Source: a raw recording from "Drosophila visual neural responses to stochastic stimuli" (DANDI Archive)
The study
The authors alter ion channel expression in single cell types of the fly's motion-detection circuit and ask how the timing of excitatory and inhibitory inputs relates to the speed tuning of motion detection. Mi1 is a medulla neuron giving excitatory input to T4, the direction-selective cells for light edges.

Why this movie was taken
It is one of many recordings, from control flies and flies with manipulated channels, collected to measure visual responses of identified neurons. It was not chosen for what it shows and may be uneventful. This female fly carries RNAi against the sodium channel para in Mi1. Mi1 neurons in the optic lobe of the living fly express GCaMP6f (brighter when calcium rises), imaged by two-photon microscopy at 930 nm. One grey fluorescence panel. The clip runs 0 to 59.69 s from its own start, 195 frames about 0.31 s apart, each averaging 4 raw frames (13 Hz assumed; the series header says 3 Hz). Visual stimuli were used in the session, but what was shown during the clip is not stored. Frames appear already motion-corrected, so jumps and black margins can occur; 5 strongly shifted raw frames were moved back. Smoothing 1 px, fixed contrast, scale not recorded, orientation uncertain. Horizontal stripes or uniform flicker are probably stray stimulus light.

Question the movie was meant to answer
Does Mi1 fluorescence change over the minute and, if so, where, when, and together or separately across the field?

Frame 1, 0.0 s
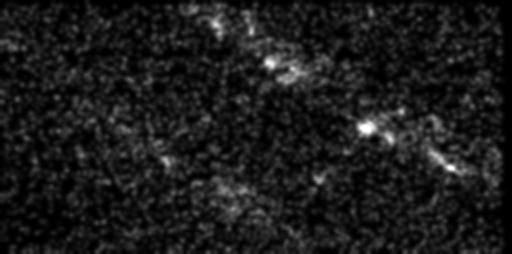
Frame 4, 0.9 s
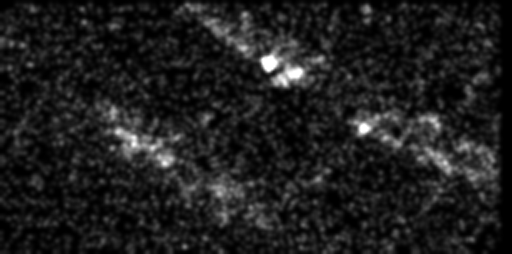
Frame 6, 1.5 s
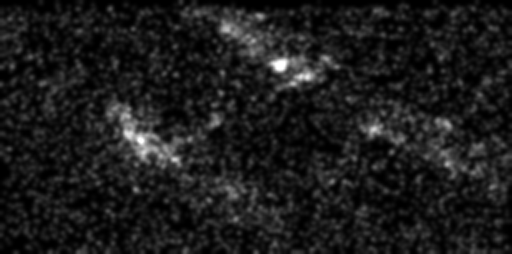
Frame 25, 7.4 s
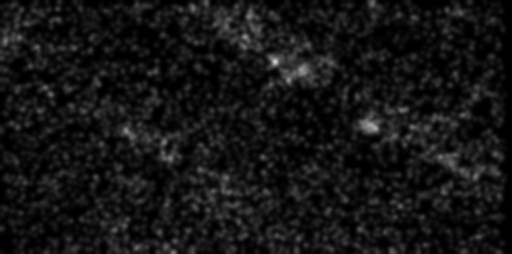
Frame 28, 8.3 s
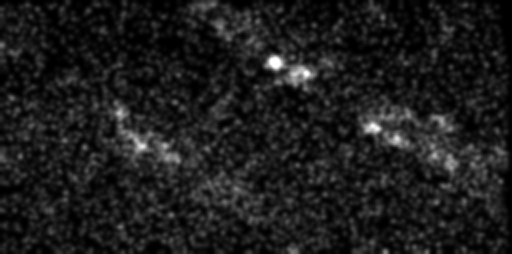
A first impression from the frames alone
About 10 s (about 32 file frames) calcium cycle confined to some Mi1 columns in both arbor rows. Seen: these arbors crest near 8.6-9.2, 18, 27-31, 39, 49 and 59 s, with lows near 4, 14, 24, 33-34, 44 and 52-54 s. The second row's main stretch and the first-row stretch before the leading spot keep little of this rhythm. Sideways shifts and the depth-marking structures do not follow the cycle. Known: Mi1 is columnar and retinotopic, so a spatially restricted or structured stimulus would drive only some columns. Inference: the cycle is a repeated stimulus seen by those columns, or less likely a shared slow state. The period in seconds depends on the assumed 13 Hz; in file frames it does not.

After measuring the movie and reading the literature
A ten-second display cycle paces Mi1 brightness
In this fly, parts of a visual cell type brighten and dim about every ten seconds, at the same pace as stray light from the visual display, so the rhythm is most likely a response to the experiment's own stimulus.

Each Mi1 neuron serves one point in visual space, so a rhythm stronger in some arbors could be a response to the display or activity of the brain's own. The causal test, a stimulus log or recording in darkness, is not available.

The reader's roughly 10 s cycle is there. In the main movie 40 of 72 arbor blocks cycle at 32.5 frames against 2 of 80 dim blocks, and nine of nine named strong regions do so at 0.16-0.26 dF/F. Crests and troughs match the reader's list. Only six cycles are seen. 'Confined' is too strong: the five weak regions are not individually significant, but share the phase and the dip. Strong minus weak is 0.116 dF/F (bootstrap 0.032-0.174), yet in the last cycle the two groups are equal.

Stray display light points to the cause. In dim pixels, row texture switches every ~16 frames between fine banding and coarse brightness variation, period 32.4-32.7 frames, in 5 of 6 movies. In all four movies whose arbor average cycles, the light has the same period and the phase between them is stable from cycle to cycle (R 0.87-0.98); the movie without switching light has 0 of 50 cycling blocks. Main-movie arbors are brighter in the coarse state, clearly in 5 of 6 cycles.

Results against this must stand beside it. Control 807 has the light cycle but no arbor-average rhythm (p 0.73). The phase differs between flies: near a switch in main and o2, in the coarse state in o3, in the fine state in eagDN. One para fly gives an inconsistent state difference (+0.05). A perfectly periodic light cannot be separated from an oscillator of equal period inside one movie.

Could processing produce it? Averaging four frames sets the sampling but cannot brighten arbors alone: dim mean does not cycle and same-row subtraction leaves 42 of 72 blocks. Averaging or scan-display beating could shape the banding; that is untested, though an abrupt 5 s switch is not what a beat would be expected to give. Motion correction and depth matter somewhat: regression lowers amplitudes 19-41%, but all nine regions stay significant. The ~27 s depth cycle is separate. The 60 s excerpt limits the period to +-2.7 frames and to one part of the session; in seconds it depends on 13 Hz.

A repeated stimulus is thus the best explanation (0.9). Columnar selectivity, and what was displayed, are inferred. No claim about para or eag is made. The source paper could not be opened. The nearest paper opened, PMC13211874, already shows Mi1 following a 10 s flash cycle. What remains is practical: stimulus timing can be read from stray light in 5 of these 6 clips.

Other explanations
Spontaneous or state-driven oscillation: about 5%. For: phase relative to the light differs between flies; control 807 has the light but no average rhythm. Against: four flies share the display's period with stable phase within each.

Slow brain movement or depth: about 3%. For: a ~27 s depth cycle is present, and regression lowers amplitudes 19-41%; PMC7485980 describes ~0.04 Hz brain-movement oscillations. Against: different period; nine regions survive.

Stray light leaking into arbors: about 1%. Against: dim mean does not cycle (amp/sd 0.05); same-row subtraction leaves 42 of 72 blocks.

Chance: about 1%. Against: p<=0.003 in nine regions, and repeats.

For the unevenness: weak signal, depth or neuropil mixing in the weak regions, about 30%. For: the weak regions keep the same phase, so part of the difference may be signal quality. Against: their frame-to-frame correlation (0.46-0.58) and CV (0.20-0.38) are comparable to the strong regions'.

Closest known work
PMC13211874 (opened, passages): nearest. Mi1 GCaMP6f under two-photon, periodic full-field flashes of 5 s ON and 5 s OFF (10 s epoch), transient plus plateau at light onset. Same: cell type, indicator, 10 s cycle. Differs: C2 silencing rather than para RNAi, and the stimulus here is not known to be a flash. Left as new: only that timing of the cycle can be read from stray light in these files.

PMC7485980 (opened, passages): ~0.04 Hz oscillation from brain movement; resembles the ~27 s depth cycle, not the 10 s rhythm.

PMC13643278 (opened, passages): Para in T4/T5; no match. PMC6884396 (opened, passages): motion behaviour and modelling; no match. PMC9474608 (source): not opened.

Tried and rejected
Alignment across flies by absolute raw frame number failed: main-o3 expected lag 90.5, best 19 and 115.

Repeated frozen noise: high-pass cycle correlation at 32.5 frames only 0.11 in the main movie (0.34 in o2, 0.27 in o3).

A single coarse/fine ratio index over narrower bands was weak (amp/sd 0.46 in main, 0.28 in control 807 with best period 55); it left out the lowest spatial frequencies. Separate powers gave 0.84-1.18 in five movies and 0.15 in 391.

Coarse column variation also cycles (0.52-0.73 in five movies); fine column variation little in four of five (0.07-0.26) but 0.49 in control 807.

The band's phase is not reproducible from frame to frame (coherence 0.05-0.10 in five movies), so banding could not be tied to a display frame rate.

Dim blocks pass p<0.01 more often than chance in some movies (7 of 80 in o2 and eagDN, 22 of 80 in 807).

